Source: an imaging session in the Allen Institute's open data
# The pause after the picture: how a resting visual cortex can seem to keep time

In this mouse, the sharpest change in the overall activity of visual cortex came when a stimulus went away. About a tenth of a second after a moving grating vanished, neurons in two visual areas and at four depths fell quiet together. They stayed quiet for roughly 150 ms and then surged back. The surge peaked about a third of a second after the grating ended, which happened to be just when the next grating was due.

A circuit that does this looks as though it has learned the beat. Here the pause and rebound kept the same schedule when there was no beat, and they mostly disappeared when the mouse ran. They appear to be the way a resting cortex reacts to the end of a brief stimulus. Two other signals did depend on context. During a long series of identical gratings, an early one drew an extra response, and some neurons fired unusually hard in the blanks. These are the better candidates for expectation, although adaptation could also explain them.

## The circuit and the experiment

Primary visual cortex (V1) receives the retina's signals through the thalamus and exchanges them with its neighbour, the lateromedial area (LM). Both areas are active even in front of a blank screen, so a stimulus can lower a neuron's firing as well as raise it. Their neurons are known to fluctuate together in a resting mouse and to fire more steadily in a running one.

The Allen Institute's OpenScope project imaged both areas at once for 73 minutes in a female mouse aged four and a half months. Her neurons, excitatory and inhibitory alike, were targeted with the calcium indicator jGCaMP8s, tethered to ribosomes to concentrate it in cell bodies. The recording holds 2,019 cell bodies, 1,143 in V1 and 876 in LM, at depths near 65, 190, 315 and 400 µm. Each site was imaged every 105 ms, so finer timings are averages across trials. Activity is given as percent change in fluorescence (ΔF/F), as firing estimated from it, or as the rate of large calcium transients, which probably mark bursts of spikes.

The mouse had no task. In the 27-minute regular block, one drifting grating appeared for 367 ms at a time, separated by 334 ms of grey. About 6% of presentations came early, came late or were omitted. Mixed blocks before and after kept this rhythm but varied the direction of drift. Next, a gapless block showed gratings back to back, and an irregular block showed the repeated grating after random gaps of 133 ms to 1.5 s, with occasional omissions. A grating moving continuously at varying speed, a film and small patches for mapping receptive fields ended the session.

The mouse ran for only 3% of the first 51 minutes, which included all the timing tests, and then for about 90% of the film and mapping.

## A grating suppresses twice as many neurons as it drives

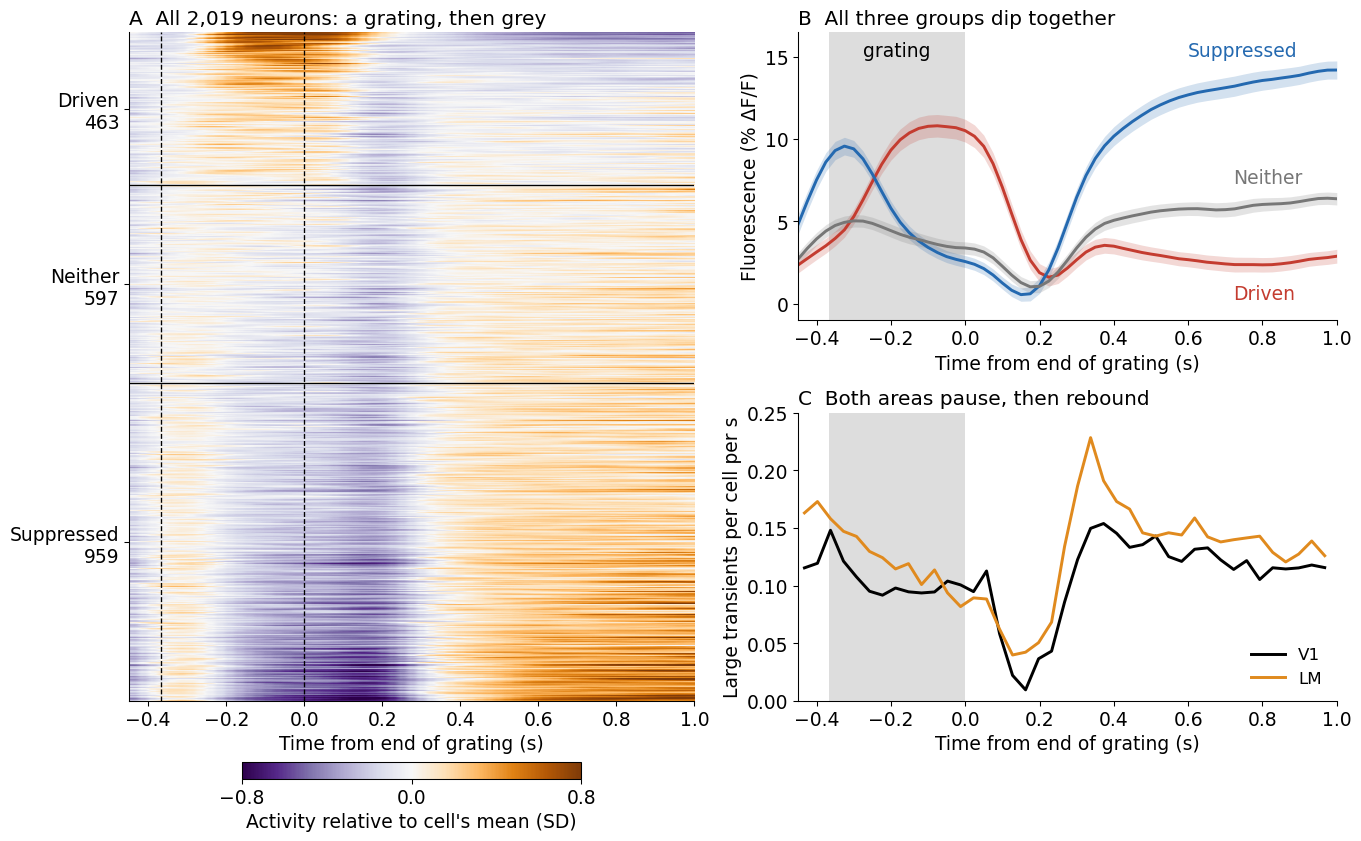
*Neurons are grouped by their response in the irregular block. A and B show them on separate trials, the one-second blanks of the regular block; C pools both blocks. Dashed lines or grey bars mark the grating. Coloured bands in all figures are standard errors across trials.*

Compared with the grey between presentations, the repeated grating drove 463 neurons (23%) and suppressed 959 (47%). The driven cells gained 11.6% ΔF/F on average and the suppressed cells lost 6.3%. The two effects nearly cancelled, and the population mean changed by only −0.4%. The grating mostly changed which neurons were active.

V1 and LM had similar proportions, but depth mattered. Near 65 µm, around the top of the cell-dense layers, only 11% of neurons were driven, against 25% deeper down. Suppression was common at every depth. It was not simply dimming of the surrounding tissue, because 44% of cells remained suppressed with that background glow removed in full.

The suppressed neurons were ordinary visual cells: 87% distinguished between directions of drift. Their suppression depended on both motion and orientation. In the mixed blocks they averaged 8.8% ΔF/F on grey and 2.1% during the repeated grating, but 6.7% when the same stripes stood still and about 6% when perpendicular stripes drifted. Across the whole population, the stationary grating evoked more activity (8.5%) than any of the 14 moving ones (4.0–7.1%).

The probable mechanism is shared inhibition. A large moving pattern excites the neurons tuned to it and recruits interneurons that hold down the rest. The interneurons could not be identified here, so this is an inference.

## When the grating ends, both areas pause

The suppressed neurons did not take over as soon as the driven ones stopped. Between 100 and 210 ms after the grating ended, large transients fell from 0.100 to 0.032 per cell per second. They then rebounded to 0.165 before settling at 0.129. The fall was deeper in V1 (77%) than in LM (55%). At all eight imaged sites, fluorescence reached its lowest point between about 170 and 205 ms.

The population dipped after 91% of on-time gratings at rest. Fluorescence fell reliably in 57% of individual neurons and rose in only 2%. With all background glow removed, these shares were 39% and 4%. Few neurons announced the end of the grating with a prompt burst. Blinks did not coincide with the dip.

Part of the pause is a slow handover, since the suppressed cells were already nearly quiet and merely stayed so. But neurons with no net response to the grating also lost more than half of their transients, and the driven cells briefly dropped below their usual rate on grey. Something seems to lower activity throughout the network.

The resting cortex also made such dips when no grating had just ended. During the continuously moving grating they occurred 39 times a minute while the mouse sat still and 3 times a minute while she ran. These were loosely timed to the passing stripes, but dips also came about 20 times a minute on steady grey. In the regular block, 77% of dips fell within one 150 ms window after the grating ended. The stimulus appears to set the timing of an event that the circuit already produces.

Losing the stimulus was not always enough. The continuously moving grating was briefly blanked eight times, and on average activity rose by about 2% ΔF/F instead of dipping by the usual 3–4%. These few trials hint that the pause needs a recently started stimulus.

Other work offers a mechanism. Claar and colleagues (eLife, 2023) electrically stimulated deep layers of motor and somatosensory cortex in awake mice. They found a silence of about 120 ms followed by a rebound, with a matching silence and burst firing in the thalamus. Running weakened both phases. My guess is that the sudden loss of fresh visual drive tips the visual thalamus and cortex into a similar cycle. The thalamus was not recorded here, and local inhibition that outlasts excitation could also produce a pause.

## The rebound is timed by the last grating

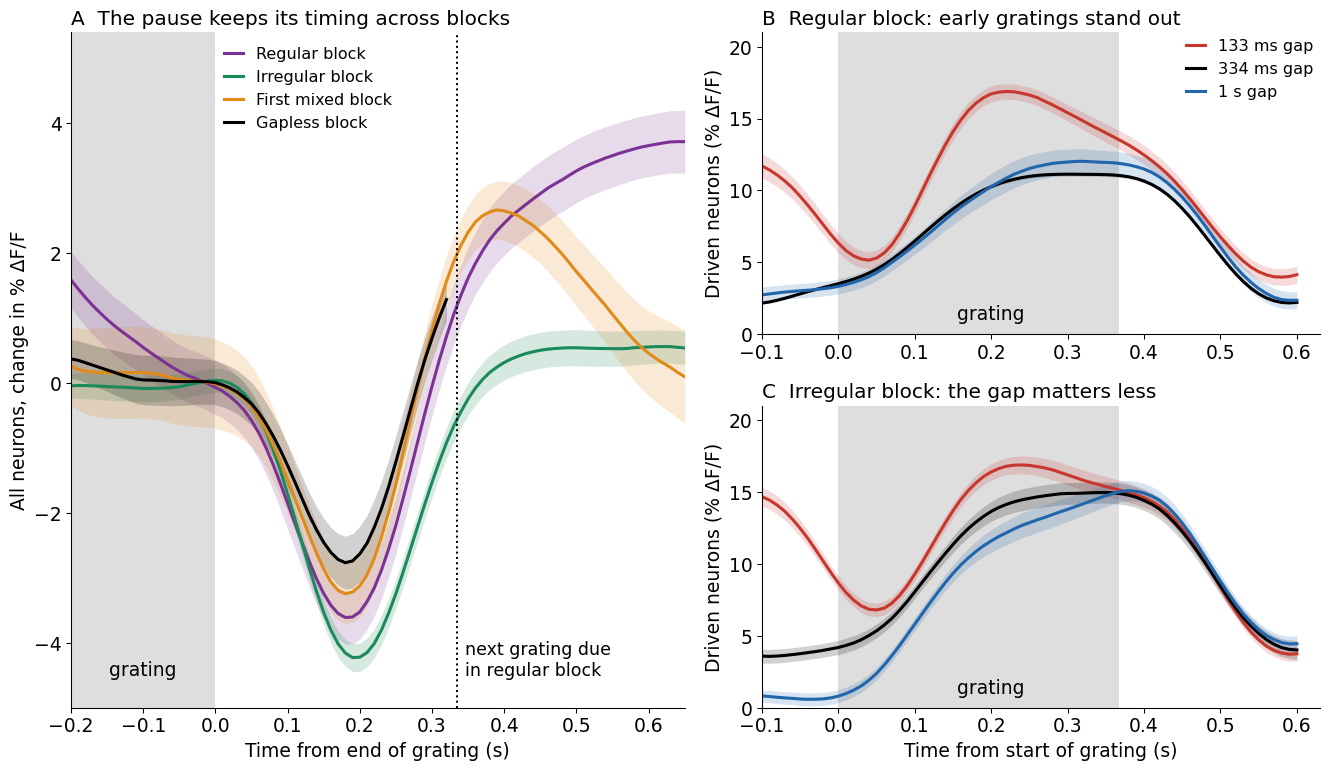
*A: all neurons during blanks that follow a grating. The gapless trace stops before the next grating can take effect. B and C: driven neurons after three lengths of gap.*

In the regular block, population activity was already rising steeply before each grating appeared. If this were learned anticipation, its timing should loosen or shift when the next grating could not be predicted.

Its timing barely changed. Activity was halfway back from the trough at 291 ms in the regular block and at 289 ms in the irregular block. The figure was 273 ms in the first mixed block, and 271 ms when a grating was dropped from the gapless block. The pause was present in the first minute of the session, although the rebound took about that long to reach full size. The length of the previous gap moved the recovery by only about 10 ms.

Gratings in the gapless block were 100 ms shorter than the others, yet the trough still came about 180 ms after the grating ended. The circuit counts from the disappearance of the stimulus.

The delay probably reflects the time the network needs to recover from inhibition. Its match to the 334 ms gap is probably a coincidence, although every block contained or followed that rhythm, so quickly learned timing is not excluded. Huang and colleagues (Science Advances, 2026) found that slower ramps in mouse visual and parietal cortex likewise reflected recovery from the previous stimulus.

## An early grating stands out mainly in the regular block

When a grating in the regular block arrived after only 133 ms of grey, the driven neurons reached 15.7% ΔF/F, against 10.2% for an on-time grating. Simple fatigue predicts the opposite. Estimated firing was about 50% higher, so leftover calcium does not explain the difference. Early responses also varied about half as much between trials.

Late gratings were just as rare but earned no extra response: 9.5% after a 484 ms gap and 10.5% after a one-second gap.

In the irregular block, where a 133 ms gap broke no rhythm, that gap again produced 15.7%. But the 334 ms gap gave 13.5% there, and in estimated firing the advantage of arriving early was under 10% and not reliable. The regular block differed mainly in its weaker response to the other gratings. The beat alone did not cause this weakening, since the same grating gave 13–15% in the mixed blocks.

The cortex may damp an expected stimulus, or it may adapt to a dense stream of one pattern. My guess is that an early grating escapes because its input arrives just as the network is about to rebound, while competing neurons are quiet. An on-time grating arrives after those competitors have resumed firing. A true response to surprise remains possible.

## Some neurons fire harder in the blanks of a repeated series

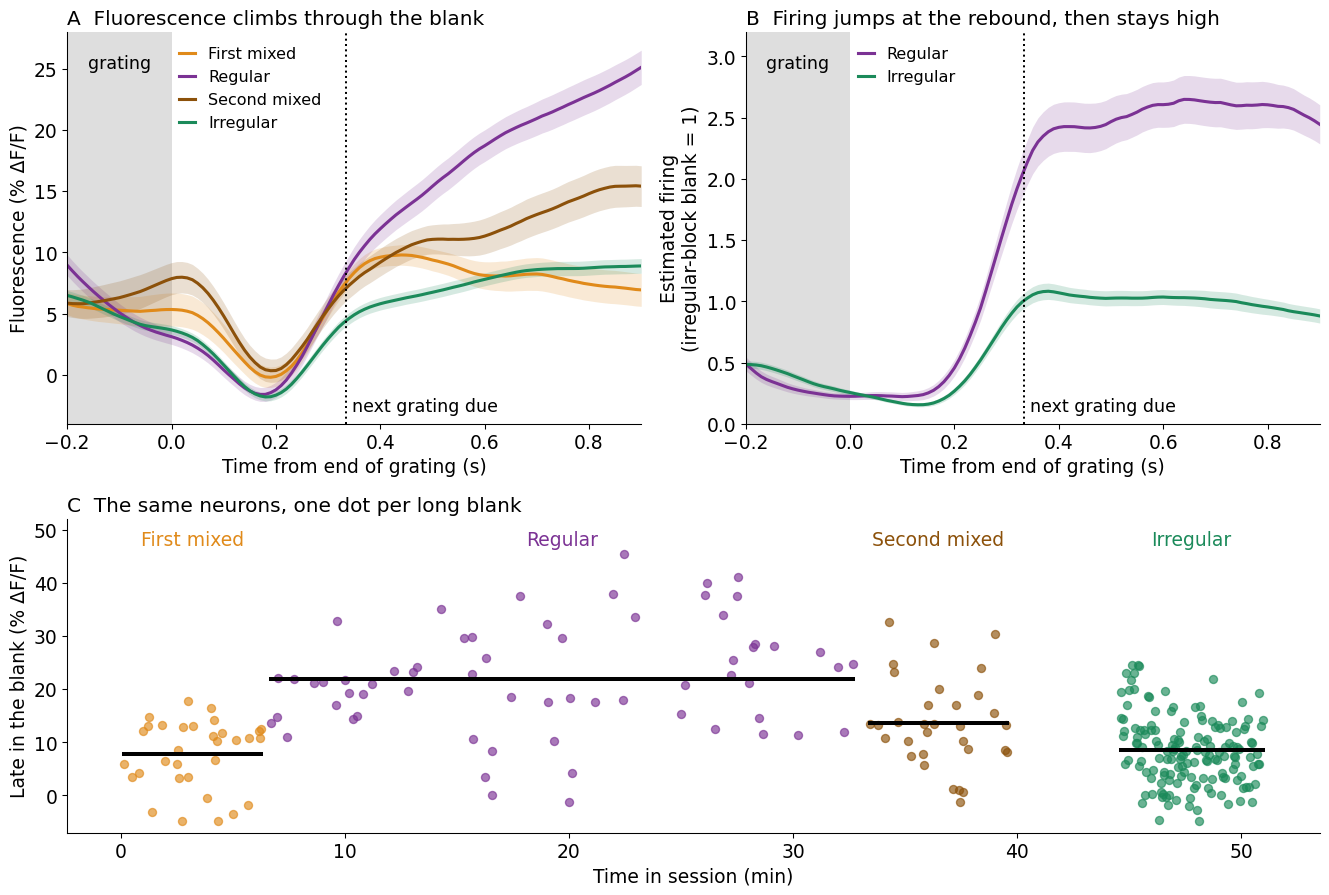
*The neurons most sensitive to context, shown on trials that were not used to pick them. Black bars are block means.*

Although context left the timing of the rebound alone, it changed its strength and what followed. Late in a one-second blank, the population was about 1.5 times as active in the regular block as in the irregular block. In all, 446 neurons (22%) were more active there and 107 (5%) less active. The enhanced cells were more common in V1 (27%) than in LM (16%), the higher area.

In the clearest cases, about 5% of all neurons, fluorescence climbed for as long as the screen stayed grey. Late in the blank they averaged about 22% ΔF/F in the regular block and 9% in the irregular block. During the grating they were equally quiet in both, near 4%. Much of the climb was calcium building up. Estimated firing jumped at the rebound to more than twice its irregular-block level and then rose by only a further 5–30%, while fluorescence nearly doubled.

The rhythm alone did not produce the full effect. With the same beat but mixed directions, these cells reached 7.6% before the regular block and 13.5% after it. That rise and fall argues against steady drift in the recording. Pupil size was nearly the same in the regular and irregular blocks and did not grow during the blank. The eyelids were narrower in the irregular block, but allowing for this left about 90% of the population's excess.

This could be a signal that an expected grating is missing, but three observations call for caution. The cells were already at twice their irregular-block level when the grating fell due, before any absence could be detected, although they were barely ahead of the mixed blocks. Their firing made no second jump once the absence was evident. And their response did not reliably grow over 27 minutes of exposure. Nitzan and Buzsáki (Science Advances, 2025) likewise found no distinct response to an omitted image in mouse visual cortex.

Tuning offers a clue. Neurons preferring stripes roughly perpendicular to the repeated ones showed a clear excess (11.0% against 7.0%), as did those preferring the opposite drift. Those preferring the repeated direction showed little (4.5% against 4.0%). My guess is an after-effect, in which neurons held down again and again become more excitable and overshoot when released. The grating filled 51% of the regular block and only 31% of the irregular one, so exposure and predictability cannot be separated. Any after-effect must build slowly, since a few seconds of denser gratings did not make the suppressed cells more active on grey.

## Running flattens the pause and steadies the response

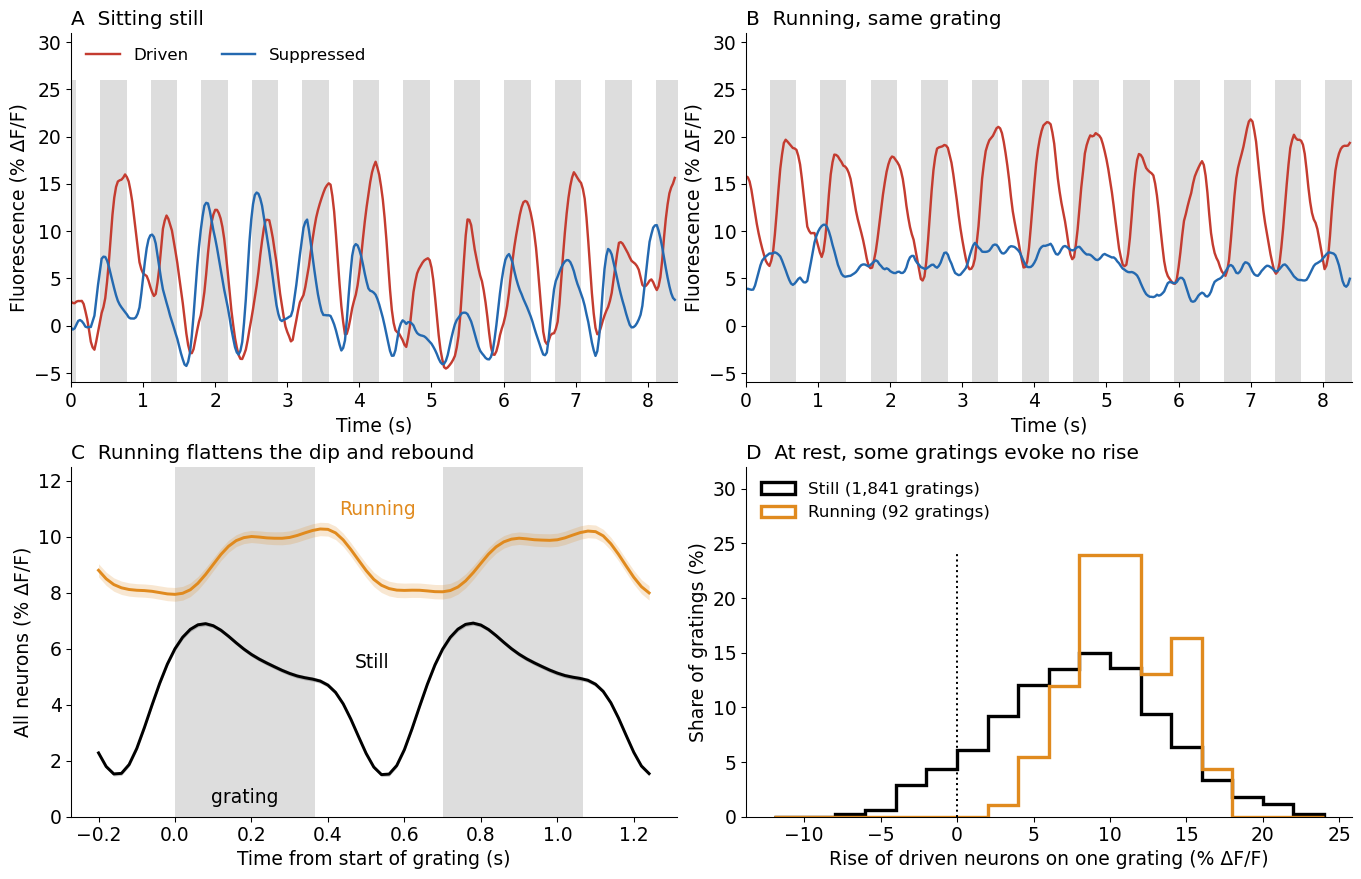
*A and B: single stretches of the regular block, with gratings in grey. C and D: on-time gratings in each state.*

Three short bouts of running in the regular block covered 92 on-time gratings, against 1,841 at rest. At rest, the population climbed during the grey gap and declined through most of the grating. During running it rose with the grating and settled to a flat, higher floor in between.

The rebound of the suppressed neurons shrank by 71%, and it was reduced in each of the three bouts. Mean activity at the time of the pause was 8.3% ΔF/F during running and 1.7% at rest. A moderately widened pupil without running left the rebound nearly intact, so mild arousal was not enough. Running came with a pupil about 60% wider and eyelids about 40% farther apart, so its effects cannot be separated from strong arousal or a better view.

The driven neurons reached nearly twice their resting level during running (20.4% against 10.8%). Most of that came from the higher floor, as the rise evoked by each grating grew only from 8.0% to 10.8%. Responses also became more dependable. At rest, 8% of gratings produced no net rise in the driven population, as did 6% when the eye was most open. During running, none of the 92 failed. V1 and LM waxed and waned together at rest, with a trial-by-trial correlation of 0.83, which points to a shared cause.

Einstein and colleagues (Journal of Neuroscience, 2017) reported that visually evoked 3–5 Hz swings in membrane voltage reduce the responsiveness of mouse visual neurons. The pauses and failed responses here may be related, although the imaging was too slow to establish such a rhythm. The neuromodulators released during running probably keep thalamic and cortical cells depolarised enough to avoid a collective silence.

## Almost every neuron responds to something, in a repeatable order

The repeated grating left 30% of neurons without a net response, but few were indifferent to vision. Of all neurons, 88% distinguished drift directions, 71% distinguished patch positions and 95% responded consistently across two showings of the film. Only about 1–2% responded to nothing shown, many of them at the shallowest depth. Imaging tends to miss silent neurons, so the true fraction may be larger.

Stimulus-specific activity emerged about 60–135 ms after onset, depending on site and stimulus. The well-driven neurons then joined in over a long span, with the middle 80% reaching half their peak between 100 and 325 ms. Their order was similar in separate blocks (rank correlation 0.59). It probably reflects where each receptive field sits relative to the moving stripes, along with differences in calcium dynamics.

LM did not consistently trail V1. For small patches, LM neurons near 190 µm reached half their peak at 84 ms, against 100 ms in V1 at the same depth. That lead vanished in the gapless block. Calcium signals are too slow to settle which area fires first.

More than 2,000 repetitions did not progressively wear the response down. The driven cells rose by 7.3% ΔF/F per grating in the first quarter of the regular block and by 8.8% in the last. The pattern across neurons was almost unchanged (correlation 0.95). The weakening relative to the mixed blocks must have set in quickly.

## What this session suggests

These results come from one mouse on one day, with blocks in a fixed order and an unknown history of earlier exposure. Within those limits, the resting cortex answered each brief grating with a stereotyped sequence: a minority of neurons fired while a larger group was suppressed, both areas paused, and the suppressed neurons rebounded. That sequence can mimic anticipation of the next stimulus.

Why steady repetition strengthens firing in the blanks and makes an early grating stand out remains unexplained. A regular rhythm with a longer gap, compared with an irregular one containing the same amount of grating, would move the expected moment away from the rebound and show whether these signals follow it.

